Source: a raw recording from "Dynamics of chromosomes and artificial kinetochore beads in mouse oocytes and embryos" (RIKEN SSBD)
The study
Anti-GFP microbeads (about 2 um) injected into prophase-arrested mouse (B6D2F1) oocytes capture GFP-tagged NDC80 with its partner NUF2, the microtubule-binding part of the outer kinetochore, making DNA-free artificial kinetochore particles. Beads and chromosomes are filmed after meiosis is resumed.

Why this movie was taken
It is the one available recording with NDC80-deltaSPC-9A, which lacks residues 612-642 (SPC24-SPC25 binding) and has phospho-deficient mutations in its N-terminal tail. No control recording is available. Left: chromosomes (H2B-mCherry, magenta) and GFP (green; coated beads plus any unbound protein). Middle: GFP alone, grey. Right: bright field, middle z plane only, so beads may be out of focus. Fluorescence is a maximum projection of 25 planes 1.5 um apart, so depth is lost. Each panel is 38.6 um wide and shows part of the oocyte. There are 145 frames, 5 min apart, 0 to 719 min; time 0 is the first available image, at an unknown delay after IBMX washout. Only 45 frames have images; black frames are missing data. The microscope apparently re-centres on the chromosomes, so whole-field shifts are not cell movement. An even bead coat can look like two crescents.

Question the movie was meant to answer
How do beads carrying this NDC80 mutant behave during meiotic maturation, in position, grouping and relation to the chromosomes?

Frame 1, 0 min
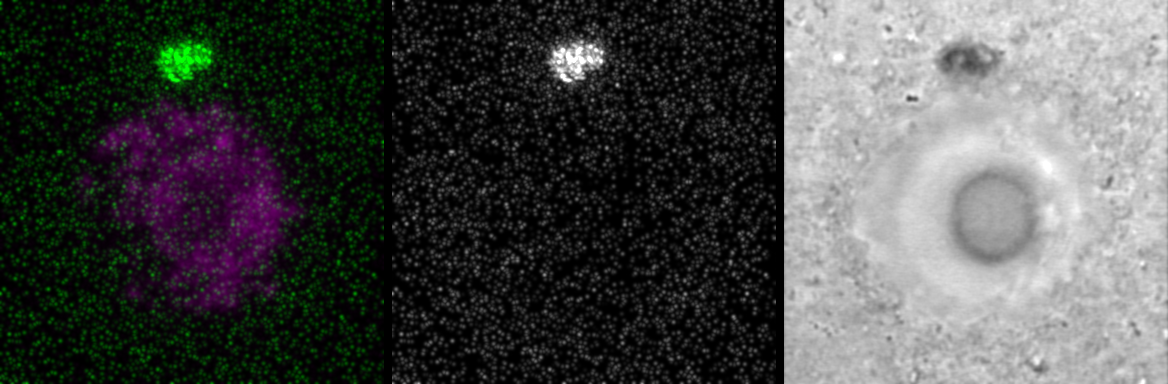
This mouse oocyte is still in meiotic prophase, with its nucleus (the germinal vesicle) intact: a smooth nucleolus sits inside a clear, round nucleoplasm, and H2B-mCherry fills the nucleus diffusely, with no condensed bivalents resolved. The GFP-bearing beads form one compact clump about 5 um across in the cytoplasm, just beyond the nuclear edge. No spindle is expected yet, so the clump probably reflects injection or bead stickiness, though cytoplasmic microtubules could contribute.

In mouse oocytes, high cAMP holds CDK1 inactive. IBMX sustains that arrest by blocking cAMP breakdown, and washing it out lets CDK1 rise and the nuclear envelope break down. Microtubules from acentriolar organising centres then build a bipolar spindle, and kinetochores attach to it through NDC80-NUF2. Aurora kinases normally phosphorylate the NDC80 tail, weakening attachments so that errors can be corrected.

The mutant on these beads resists that phosphorylation, so its grip may be unusually stable, and it cannot recruit SPC24-SPC25, which links NDC80 to the inner kinetochore. The experiment therefore asks what microtubule-binding NDC80-NUF2 can do on a particle without DNA, centromere or sister kinetochore: whether beads separate, join the spindle, align with chromosomes or gather at a pole. For now, the nuclear envelope separates them from the chromosomes.

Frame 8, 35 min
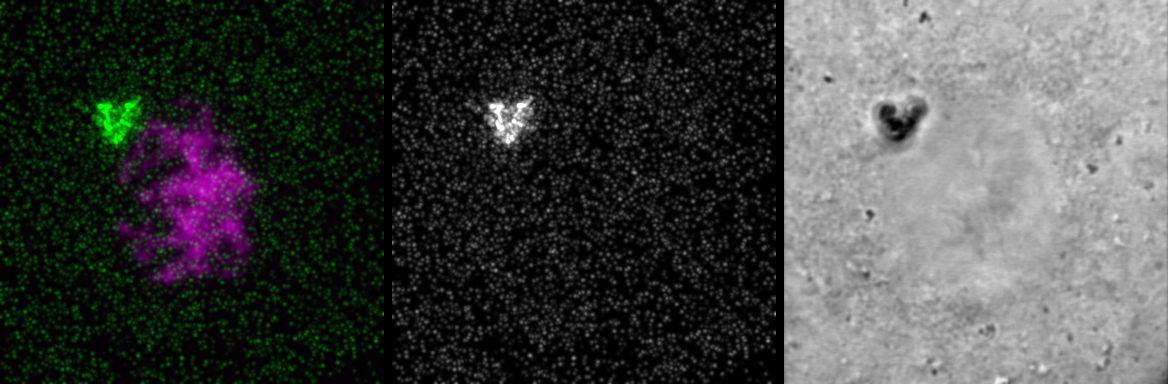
The oocyte has resumed meiosis and broken down its nuclear envelope at some point between 5 and 35 min. The nucleolus and sharp nuclear border present at 5 min are gone, leaving a faint, organelle-poor area where the nucleus was. CDK1 activation probably drove this, by disassembling the lamina and nucleolus and condensing the chromatin. H2B-mCherry now marks a brighter, clumpier mass, shrunk from about 22 µm across to 14 by 18 µm, though individual bivalents remain unresolved.

The beads stay together but now lie within about 1 µm of the chromatin, at the edge of the cleared area, and the clump's centre has come from 14 to 11 µm from the chromatin's. The clump is darker and better defined in the middle bright-field plane, though not yet sharp, so it has probably come closer in depth too. Its new V shape may be rearrangement or simply rotation. With the envelope barrier gone, microtubules forming around the chromosomes could reach NDC80-NUF2, but chromatin contraction and cytoplasm flowing into the nuclear space could equally explain the approach. Microtubules are unlabelled, so attachment is not shown.

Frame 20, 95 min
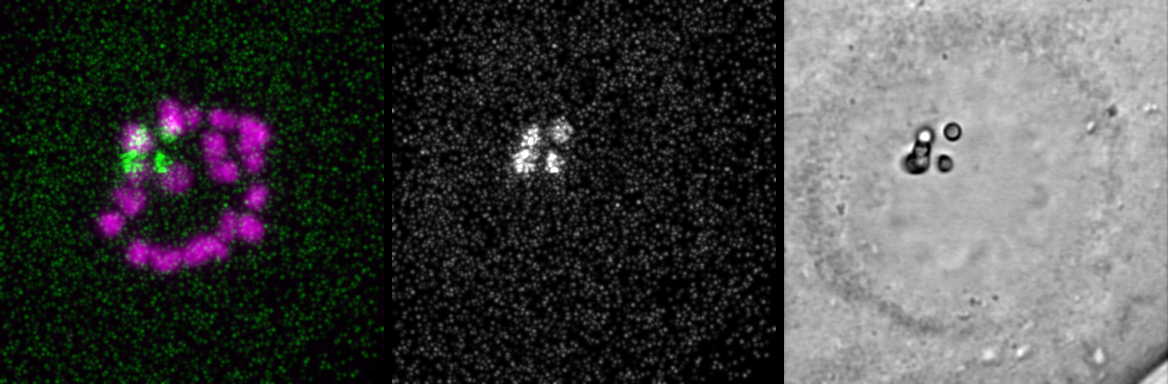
The oocyte has entered prometaphase. Its chromatin has condensed into separate bodies, probably bivalents, which have spread by 95 min into an open ring about 17 um across. Overlap in projection prevents a reliable count of the expected 20. In other mouse oocytes, bivalents move to the surface of a growing microtubule ball and then form a belt around the early spindle, so this ring probably reflects that stage. The organelle-poor area has widened and gained a granular rim, as when organelles gather around a forming spindle.

The beads first reached the chromatin's edge as a touching cluster, then partly came apart. Two now stand alone beside a remaining stack, all within or along one side of the ring. Microtubules gripping NDC80-NUF2 on each bead could pull them in different directions, but pushing by microtubules or chromosomes, or loosening of sticky contacts, remains possible. Bead-chromosome overlap does not show binding, and the beads have not spread around the ring as the bivalents have.

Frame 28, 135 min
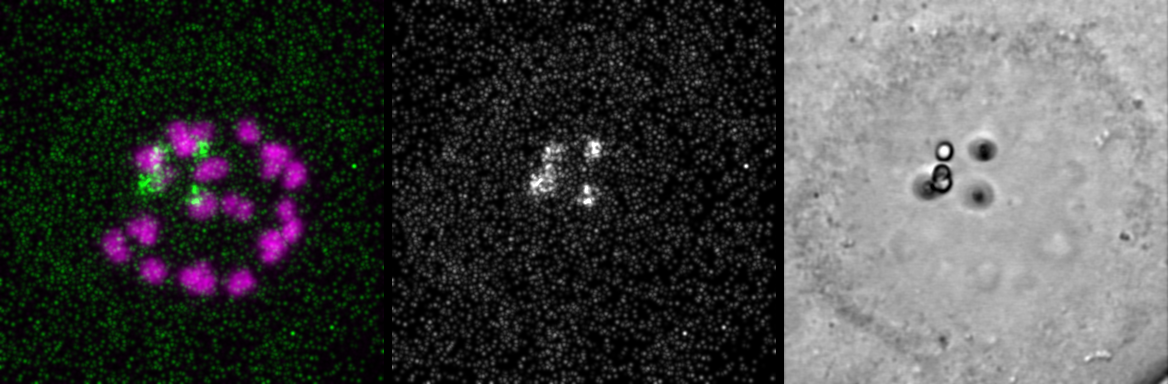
The oocyte remains in prometaphase. Its bivalents are still spreading: the ring has widened from about 17 µm to roughly 20 by 18 µm, with clearer gaps between many bodies. Several bodies now lie inside the outline, which would fit a shell of chromosomes seen in projection. A growing microtubule ball probably carries them outward, and neither a plate nor a bipolar axis is evident.

The beads are dispersing too. At least five can now be distinguished: the two single beads have moved from about 3 to 4.5 µm apart and farther from the former stack, where a gap has opened between two beads. Differing focus in bright field shows they have also separated in depth. This continued parting makes one rigid, sticky aggregate less likely and suits microtubules acting on individual beads through NDC80-NUF2, although passive spreading with the expanding structure remains possible. All beads stay on one side of the ring, so separation has not brought a bivalent-like distribution.

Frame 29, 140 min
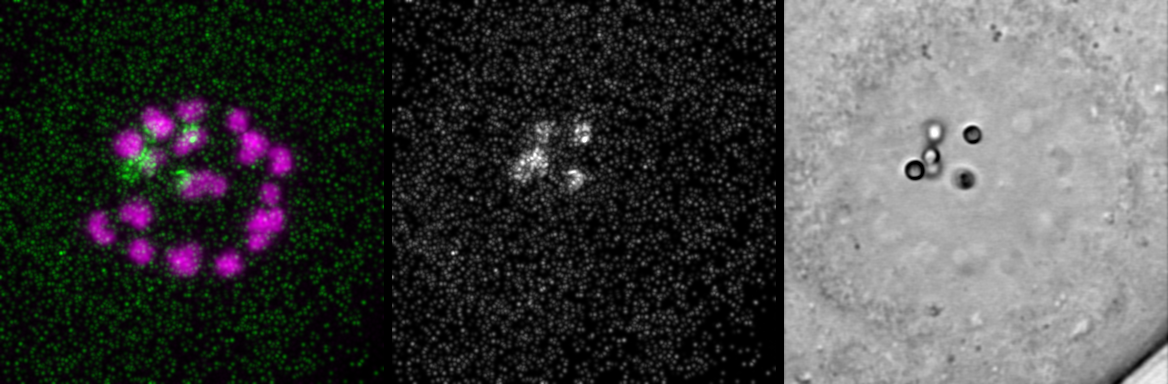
The oocyte stays in early prometaphase: individual bivalents shift while the overall ring keeps its size, about 20 by 18 µm, so its expansion has slowed or paused over these 5 min. Once the common field shift is discounted, one inner bivalent has moved roughly 1.5 µm to overlap the upper single bead, two other inner bodies have closed their gap, and a touching pair at the ring's edge has separated. Uneven motion at this scale suits bivalents being pulled or pushed individually by microtubules rather than carried on one rigid shell.

The beads, by contrast, hold nearly the same spacing and remain on one side of the ring. Most change focus in the same sense, pointing to a shared shift in depth or focal plane rather than independent movement. The bivalent therefore came to the bead, not the reverse, and in projection it may simply lie above or below it. Stable NDC80–microtubule grip could hold beads in place, but so could simple lack of force.

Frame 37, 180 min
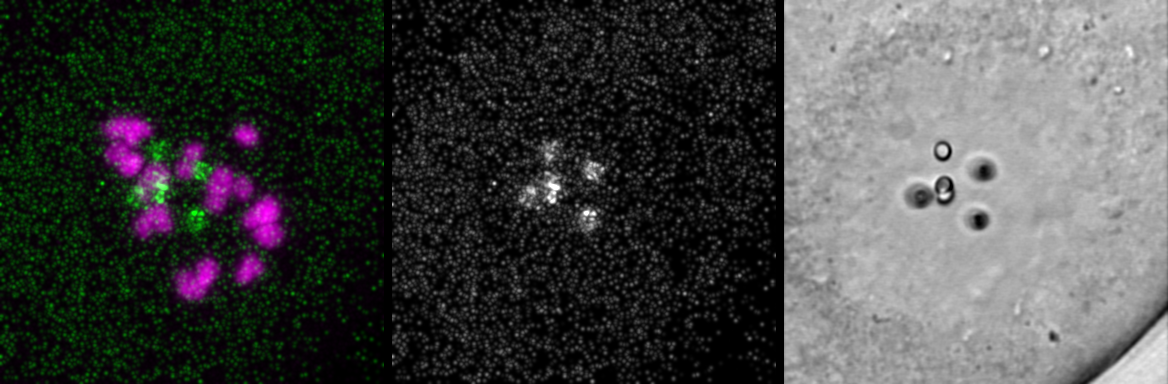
The oocyte is still in prometaphase, but its bivalents have reorganised. The open ring has broken into uneven groups, with several now inside the outline and no net expansion (about 18 by 19 µm). Between 155 and 165 min, one body at one edge moved about 2 µm inward and met its neighbour. Microtubules are probably re-sorting bivalents as the spindle matures, though rotation of a tilted shell could contribute. No plate or clear spindle axis is visible.

The beads change more slowly. They keep their arrangement while the widest spacing grows only from about 6.8 to 7.5–7.8 µm; the largest single change is between one bead of the former stack and the lower single bead, which part from 5.7 to about 7.5 µm. Six beads can now be told apart, including a close pair left from the stack. They remain off-centre, though more surrounded by bivalents, partly because bivalents moved. Bivalents repeatedly overlap and leave the two single beads; the lower bead is clear of them by 180 min. This argues against lasting bead–chromosome attachment. Slow spreading fits microtubule forces on NDC80-NUF2, but passive stretching remains possible; shared focus changes show little independent depth movement.

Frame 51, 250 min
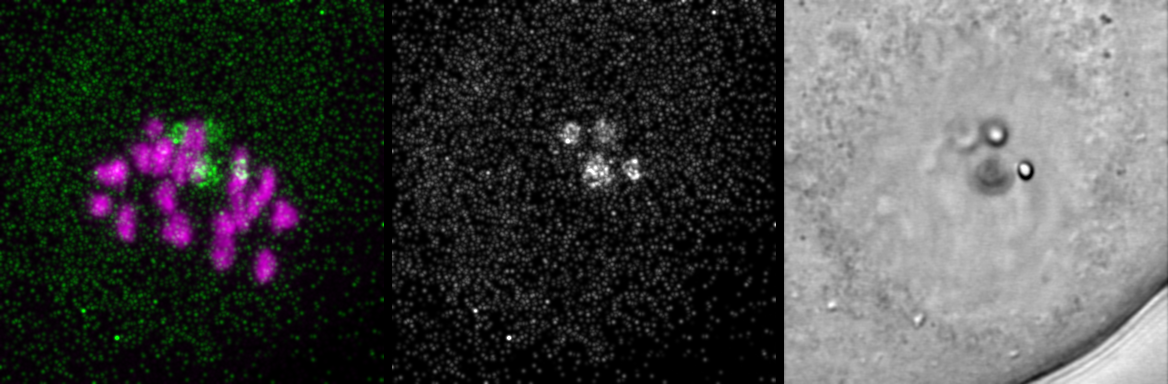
The oocyte is still in prometaphase, but its bivalents are now coming under more organised forces. At 210 min the array had narrowed to an oblique belt about 21 by 9 µm, with no clear common bivalent orientation. This would fit a chromosome belt around an early spindle seen edge-on, though rotation of a tilted ring would look the same. By 250 min it has thickened again to about 20 by 17 µm, so the belt was not a lasting plate. Around 20 chromatin bodies, close to the expected number, can be told apart, and many are stretched to 3–4 µm with strongly parallel long axes. This shared orientation suggests a bipolar spindle has formed along that axis and is pulling homologous kinetochores toward opposite poles. With the spindle unlabelled, the axis is only inferred.

The beads lay along the belt at 210 min, but by 250 min they occupy four sites toward one edge of the array, about 4–5 µm from its centre, probably with two overlapping in depth at the broadest one. Their widest spacing is unchanged at 7–8 µm, so the earlier spreading has stalled. Microtubules could be drawing NDC80-NUF2 beads poleward, but turning or reshaping of the array could also shift them. One bead overlaps the end of a stretched bivalent, without proving attachment; the 30–40-min gaps limit individual tracking.

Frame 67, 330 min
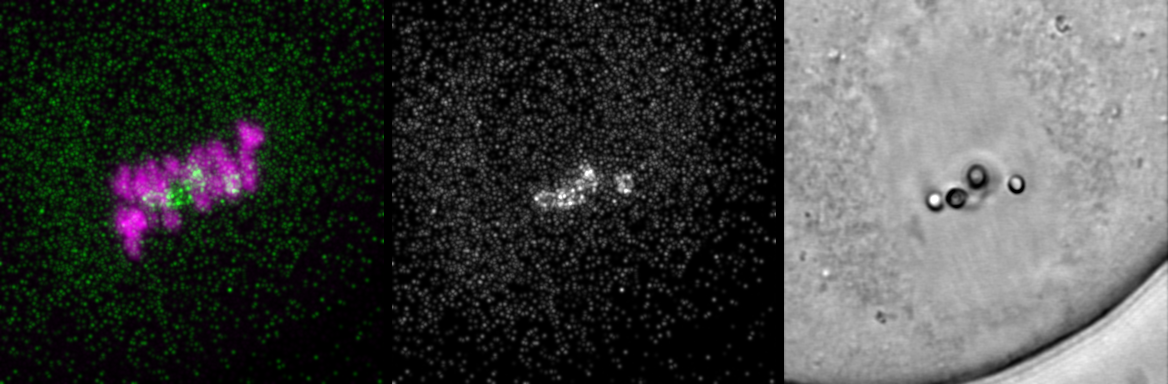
The oocyte has moved from prometaphase to a metaphase-like plate, and the beads have congressed with its bivalents. The chromosome array narrowed along the inferred spindle axis from about 16 µm to 14 µm by 265 min, 9 µm by 290 min and roughly 7 µm by 330 min, with bodies at both ends still straggling. Faint fibrous striations crossing the plate now support the bipolar axis inferred earlier.

The bivalents gathered first and the beads followed. At 265 min two beads lay poleward of the chromosomes; at 290 min a pair still sat just off that edge of the narrowed array; by 300 min all visible beads overlapped it. By 330 min they form a loose row about 9 µm long within the plate. Rotation alone would not readily align them with a narrow, edge-on plate. The poleward gathering I considered was therefore not their outcome here.

DNA, centromeres and sister kinetochores on the particles thus seem dispensable for reaching the equator. Microtubules from both poles probably grip each bead through NDC80-NUF2, but transport along bundles or by neighbouring bivalents remains possible. Without a control, the role of 9A is unknown.

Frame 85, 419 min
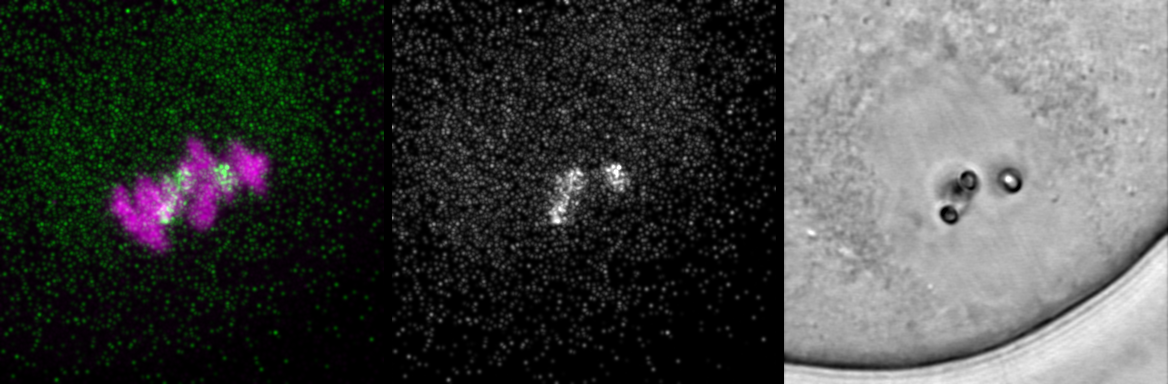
The oocyte is holding a bipolar metaphase-like spindle, with the beads still balanced among the bivalents. The lone outlying bivalent at one end rejoins the plate by 360 min. The plate keeps its roughly 16 µm length, with several chromosome bodies drawn out across it, as expected if homologous kinetochores are pulled oppositely. No anaphase has begun, about 6.5–7 h after envelope breakdown, which is not unusually late for a mouse oocyte.

The beads lie in a single row at 360 min, then regroup by 389 min into an oblique set and a separate site, probably with some overlapping in depth. Their outermost centres now lie about 7 µm apart, down from 8. They rearrange within the equator without leaving it, supporting sustained balancing forces; rotation of the plate about the spindle axis could produce the same regrouping.

By 419 min the plate is also 2–3 µm closer to the nearby cortex, mostly since 389 min. This may be early spindle migration, which in other mouse oocytes is actin-driven.

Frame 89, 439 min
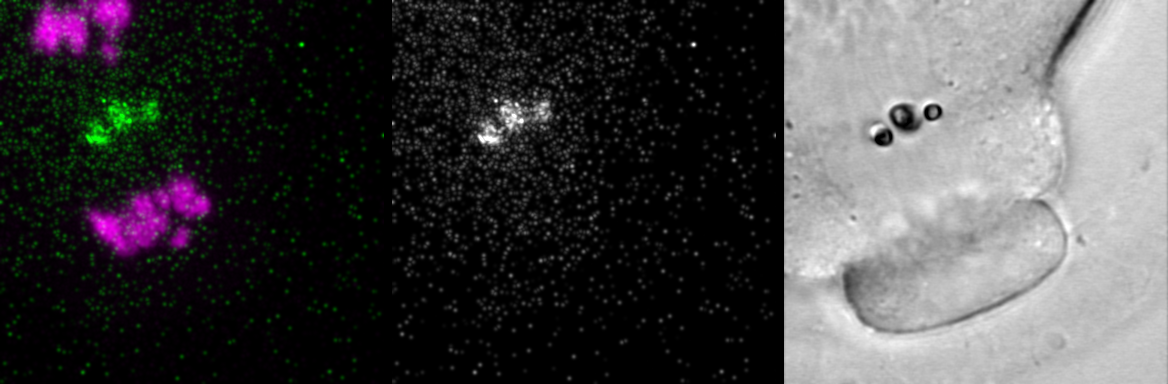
The oocyte has gone through anaphase I. APC/C has probably freed separase to cut the cohesin joining the homologues: by 429 min the plate has opened to about 12 µm along the spindle axis, and by 439 min two chromosome sets lie at least 20 µm apart, with no chromatin visible between them. The cortex around the outer set bulges as the first polar body begins to form. A notch in the oocyte surface, roughly level with the beads, is probably the furrow, and there is no sign that division has finished.

The beads stay behind, about 10 µm from each set. A bead has no cohesin-linked halves to separate, so microtubules from both poles may still hold it through NDC80-NUF2, though trapping in midzone bundles would look the same. Neither set carried them away, which weakens the idea of firm attachment to bivalents. Their row shortens from about 7 to 5.5 µm, perhaps as the midzone compacts. The beads evidently did not prevent anaphase; any effect of 9A remains untested.

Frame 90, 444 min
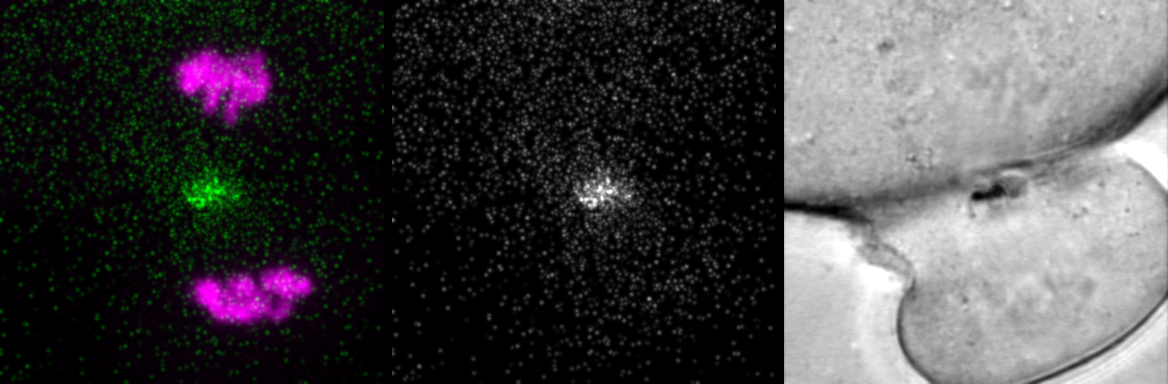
The oocyte is cutting off its first polar body, and the beads are caught in the division plane. A dark boundary, probably the ingressing actomyosin furrow, now crosses most of this bright-field plane where 5 min earlier there was only a notch, so the notch was indeed the furrow. A single plane cannot show whether abscission is complete.

One chromosome set lies in the oocyte and the other in the polar body, about 21 µm apart and little farther than before, so most separation preceded this rapid ingression. The outer set has compacted, and the inner set trails arms toward the midzone, as expected when kinetochores lead.

The beads remain about 11 µm from each set. Their row has shrunk to roughly 5 µm across and appears as a dark smear at the boundary, so the furrow is probably squeezing the midzone around them, although rotation or defocus could contribute. NDC80-NUF2 may still hold microtubules there, but mechanical trapping now explains their position equally well.

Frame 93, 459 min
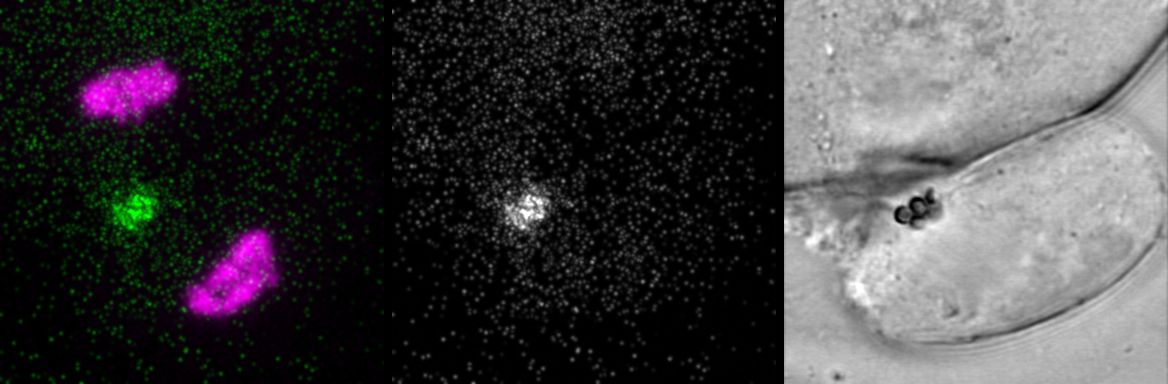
The oocyte is completing, or has just completed, first polar body extrusion. A continuous border now separates much of the two cells, and the polar body has rounded into an oval, though one plane cannot show whether a cytoplasmic bridge remains. Both chromosome sets have compacted, with the oocyte set largely drawing in its trailing arms. They remain about 21 µm apart, so segregation has stopped. The polar-body set has turned nearly 40°, more than the oocyte set (about 20–25°) or the border, suggesting that the shared spindle no longer holds them parallel.

The beads have gathered into a touching cluster about 4 µm across, with at least three sharp in bright field. They remain about 12 µm from either set but now lie roughly 5 µm off the line joining them, apparently just on the polar-body side of the border. Furrow closure probably swept them aside with the collapsing midzone. Residual microtubule binding through NDC80-NUF2 remains possible, and a midbody location or final inheritance by the polar body is not established.

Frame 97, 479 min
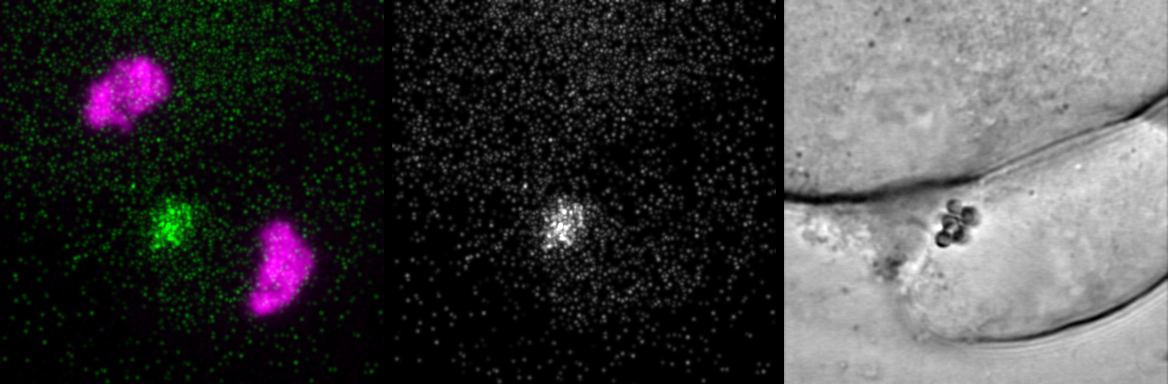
The oocyte has now largely separated from its polar body, and the beads are going with the polar body. The oocyte's edge runs as a smooth, unbroken border past the beads, though a cytoplasmic bridge outside this plane remains possible. The polar body, its chromosomes and the beads have all shifted 4–5 µm along the oocyte surface. The beads stay about 12 µm from the polar-body set while their distance from the oocyte set grows from 12 to 14 µm. This strengthens the case for polar-body inheritance, although they still sit near its membrane.

Both chromosome sets remain condensed and turn by roughly 20–25°. In mouse oocytes meiosis II follows without an interphase, so the oocyte set is probably entering a new spindle; none is visible.

At least five beads now resolve in a compact cluster 4–5 µm across. Confinement or sticking after midzone collapse explains this without NDC80-NUF2 activity, although residual microtubules could contribute.

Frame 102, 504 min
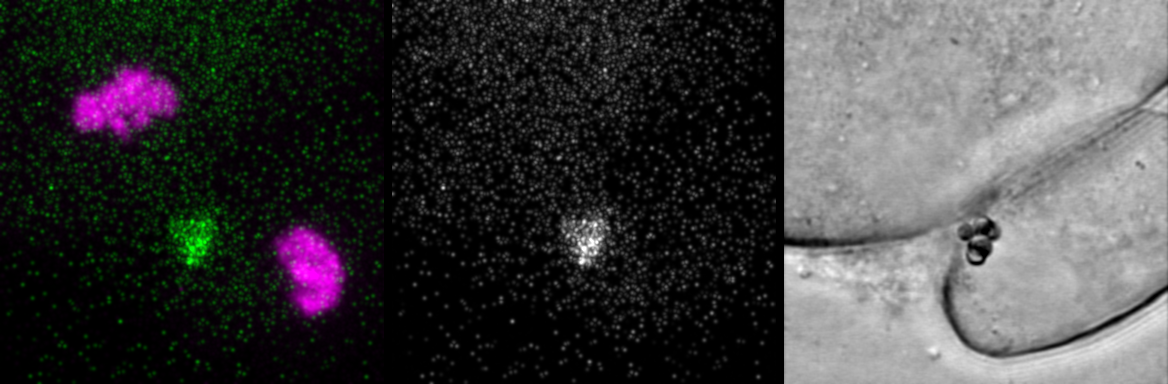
The oocyte and polar body are becoming more sharply defined as two cells. The granular, uneven end of the polar body has given way to a smooth, rounded membrane, as expected when the cortex recovers after cytokinesis. That membrane leads up to the beads, which stay touching in a cluster 4–5 µm across, in the polar body's corner against the oocyte. The uppermost ones still overlap the junction, so a remaining bridge or midbody could be holding them, and inheritance is very likely but not proven.

The beads remain about 12 µm from the polar-body chromosomes while their distance from the oocyte set grows from 14 to 15.5 µm. They therefore travel with the polar body, probably by confinement; nothing here requires NDC80-NUF2 to be gripping microtubules.

Both chromosome sets reorient again. The oocyte set lengthens slightly, to about 10 µm, and looks lumpier, with no decondensation. Its chromosomes are probably being rearranged by a forming meiosis II spindle, but rotation could also lengthen the outline.

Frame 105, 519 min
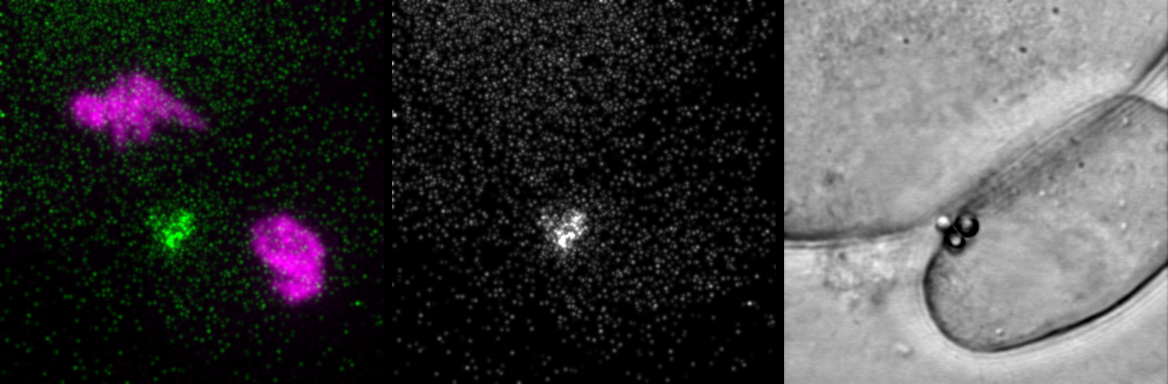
The oocyte is probably moving its chromosomes with a forming meiosis II spindle. Its set lengthens from about 10.5 to 14 µm, mainly after 509 min, as one end extends a faint, tapering arm toward the side facing the polar body. An asymmetric arm suits a few chromosomes pulled or pushed by new microtubules better than simple rotation, though tilt could still expose chromatin previously hidden in depth. No plate is evident, and the polar-body set stays compact.

The polar body, its chromosomes and the beads slide back about 2 µm along the oocyte surface. The beads keep their 12 µm distance from the polar-body set but come from 15.5 to 12.5 µm from the oocyte set, so their earlier retreat was partly reversible whole-polar-body movement. They stay clumped while shifting focus, with one now right at the junction. Confinement or tethering there explains this; the growing arm does not reach them, so nothing shows NDC80-NUF2 engaging the new spindle.

